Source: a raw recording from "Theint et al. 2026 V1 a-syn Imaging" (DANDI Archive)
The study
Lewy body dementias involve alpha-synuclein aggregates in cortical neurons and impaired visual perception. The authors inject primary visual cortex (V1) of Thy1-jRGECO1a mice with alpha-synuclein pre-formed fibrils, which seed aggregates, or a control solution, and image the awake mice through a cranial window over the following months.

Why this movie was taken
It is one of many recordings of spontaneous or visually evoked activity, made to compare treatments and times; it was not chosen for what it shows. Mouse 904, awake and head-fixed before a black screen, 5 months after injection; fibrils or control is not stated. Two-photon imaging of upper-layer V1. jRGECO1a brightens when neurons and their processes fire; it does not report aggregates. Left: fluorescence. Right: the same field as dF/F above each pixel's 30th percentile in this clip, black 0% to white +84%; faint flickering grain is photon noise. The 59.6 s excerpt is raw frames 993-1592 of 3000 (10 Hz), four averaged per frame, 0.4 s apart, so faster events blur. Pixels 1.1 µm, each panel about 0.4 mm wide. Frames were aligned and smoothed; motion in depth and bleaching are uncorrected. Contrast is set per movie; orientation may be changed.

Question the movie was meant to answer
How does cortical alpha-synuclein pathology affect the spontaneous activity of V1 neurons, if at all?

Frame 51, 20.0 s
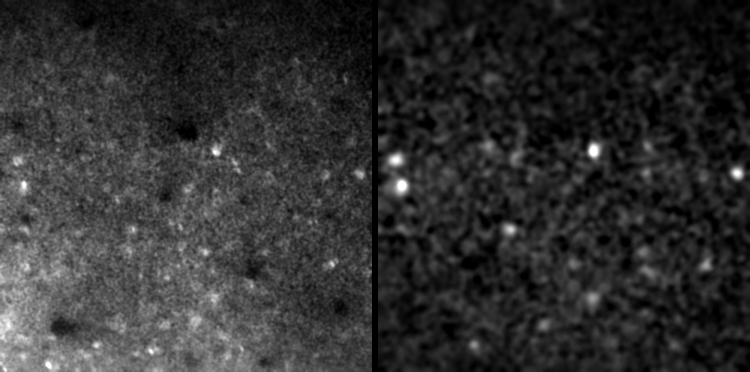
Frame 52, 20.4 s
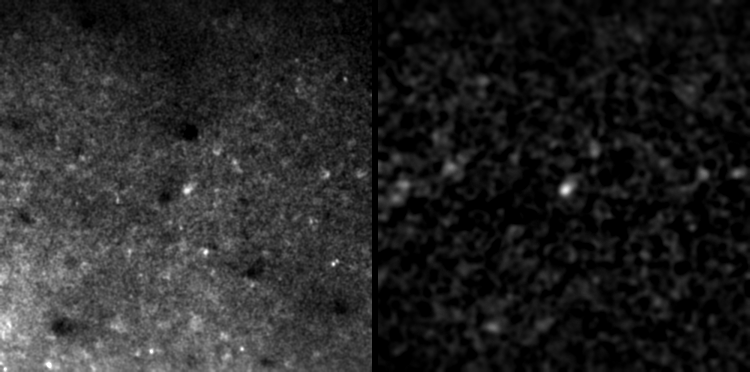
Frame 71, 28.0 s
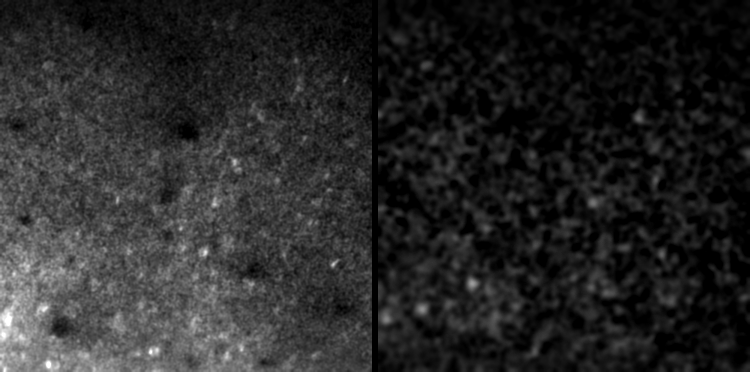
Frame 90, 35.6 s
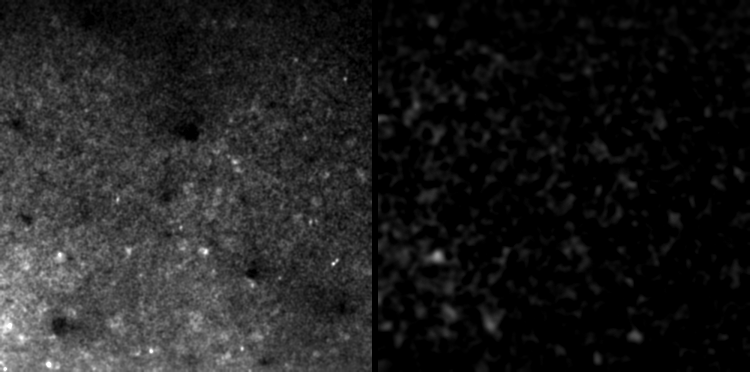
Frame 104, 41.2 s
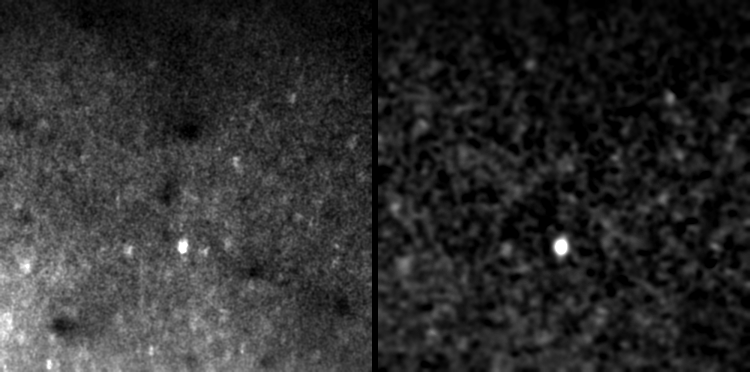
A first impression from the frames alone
The same scattered group of neurons fires together twice, about 28 s apart. Seen: at 20.0 s and again at 47.6 s, bright spots appear in matching positions at these four sites, within about a soma width by eye. The notes treat the two events as unrelated new sets. The neuron beside the vessel was already raised one frame earlier both times (19.6 and 47.2 s, from the notes), so the order may partly repeat. Tissue was moving at 20.0 s but steady at 47.6 s, which makes a shared movement artefact unlikely. Established: recurring spontaneous ensembles are known in V1. Inference: distant members point to common input or a distributed recurrent assembly, not to contact between neighbours. Membership is partial: the burster is strong only at 47.6 s. Two events in one minute may be chance among many active cells.

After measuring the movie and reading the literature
Four distant V1 neurons repeatedly fire together
In one minute of recording from one awake mouse, the same four widely spaced visual-cortex neurons lit up together twice, about 28 seconds apart, and partly twice more, a small example of the recurring neuron groups already known in this brain area.

Tests that could not be run come first: the full 3000-frame recording, behaviour or pupil, and fibril against control. The strictest whole-clip test is also weak: the best frame-pair overlap reaches p 0.048 or 0.13 at a 4 SD threshold and 0.8-0.9 at 5 SD.

What is seen is clear. Four neurons, 159 to 371 µm apart in upper-layer V1, are all active at 20.0 s and at 47.6 s (4 of 4 cells, 2 of 2 events), 6 to 15 robust SD above baseline, with spot centres matching within about 2.5 µm. Three of the four recur near 17.6 s, and again, one of them weakly, near 57 s. Among cells detected without reference to the claim, 6 are shared between the two events where 1.5 are expected; the other 19 active cells are not shared.

Because the pair was chosen by eye, the deciding test leaves both events out. The four remain coupled: mean correlation 0.22, 0 of 5000 shifts as high, and p 0.001 against shifted data given the same selection. Dropping the 15 worst-aligned frames changes nothing, and the coupling appears in both halves of the clip. It is nevertheless loose. Removing the two partial events lowers it to 0.11-0.15; two of six pairs are hardly coupled; all six shared cells give 0.12; and the four are the strongest quartet among those six.

One statement of the first reader is wrong: the tissue was not steady at 47.6 s. Both event frames are among the worst-aligned 4%. Movement did not make the spots, since 0 of 11 other badly aligned frames show the group and the partial events lie in ordinary frames. A twitch or arousal could still be the common input. That, or local wiring, is untested. The vessel-side cell leads both times, below the frame time. Averaging four raw frames means 'together' is within about a second; it cannot select the same distant somata twice.

Recurring sets occur in 4 of 5 other movies, more strongly than here, and not in the fifth. The four cells could not be followed: one same-mouse movie shows other tissue, and the one-month movie covers two positions, with no joint firing.

Recurring spontaneous ensembles in awake mouse visual cortex are established (PMC8376248); nothing new in kind remains. The source paper could not be opened, the record does not mention co-activity, and with treatment unknown nothing here bears on alpha-synuclein. Verdict: a true, modest example of a known phenomenon, cause undecided.

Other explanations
1. Shared movement or arousal drive. For: both full events fall on badly aligned frames, and frame 51 has the highest population activity of the clip. Against as a simple rule: in the 11 badly aligned frames outside the events, 0 of 11 show the group active; activity and alignment are uncorrelated (r 0.04); the two partial events are in ordinary frames (43rd-86th percentile); coupling is unchanged without the badly aligned frames. No behaviour record. About 40%.
2. Local recurrent assembly. Not testable here; about 30%.
3. Chance. For: best-pair p 0.05 to 0.94 depending on threshold. Against: held-out coupling, p 0.001 with matched selection. About 17%.
4. Movement or focus artefact making the spots. Against: background residuals of the two events are not notably alike (r 0.014, 83rd percentile), soma-shaped spots lasting 1-3 frames, also seen in well-aligned frames. About 3%.
5. Fibril-induced synchrony. Treatment unknown, recurrence stronger in 4 other movies; no evidence.

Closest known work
Nearest: PMC8376248 (passages opened), Perez-Ortega et al., eLife 2021. Same: two-photon imaging of layer 2/3 visual cortex in awake mice before a static screen, recurring spontaneous ensembles tested against circular shifts and mapped in space; its introduction cites earlier reports. Different: GCaMP6, no fibril injection, 5-min sessions, locomotion recorded, formal clustering. Left as new: nothing in kind, only one more example with jRGECO1a in a mouse of unknown treatment.
PMC8643497 (passages opened): fibril-seeded mice, awake two-photon imaging, pairwise correlation against circular shift. Different: somatosensory cortex, striatal seeding; correlation raised during whisking, not when stationary.
PMC11785254 (passages opened): raised spike coherence after fibrils in sensorimotor cortex; not ensemble recurrence.
PMC5030095 (search abstract only, not opened): behavioural-state modulation in mouse V1.

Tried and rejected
- First shuffle test inflated the circular-shift null through wrap-around pairs; redone.
- Movement as maker of the spots: rejected.
- Fixed firing order: unresolved, inconsistent beyond A.
- Tight four-cell assembly: not supported; B-C and C-D hardly coupled outside the events.
- Following the cells in same-mouse movies: not possible for all four.
- Not runnable: all 3000 raw 10 Hz frames, behaviour or pupil, fibril against control.

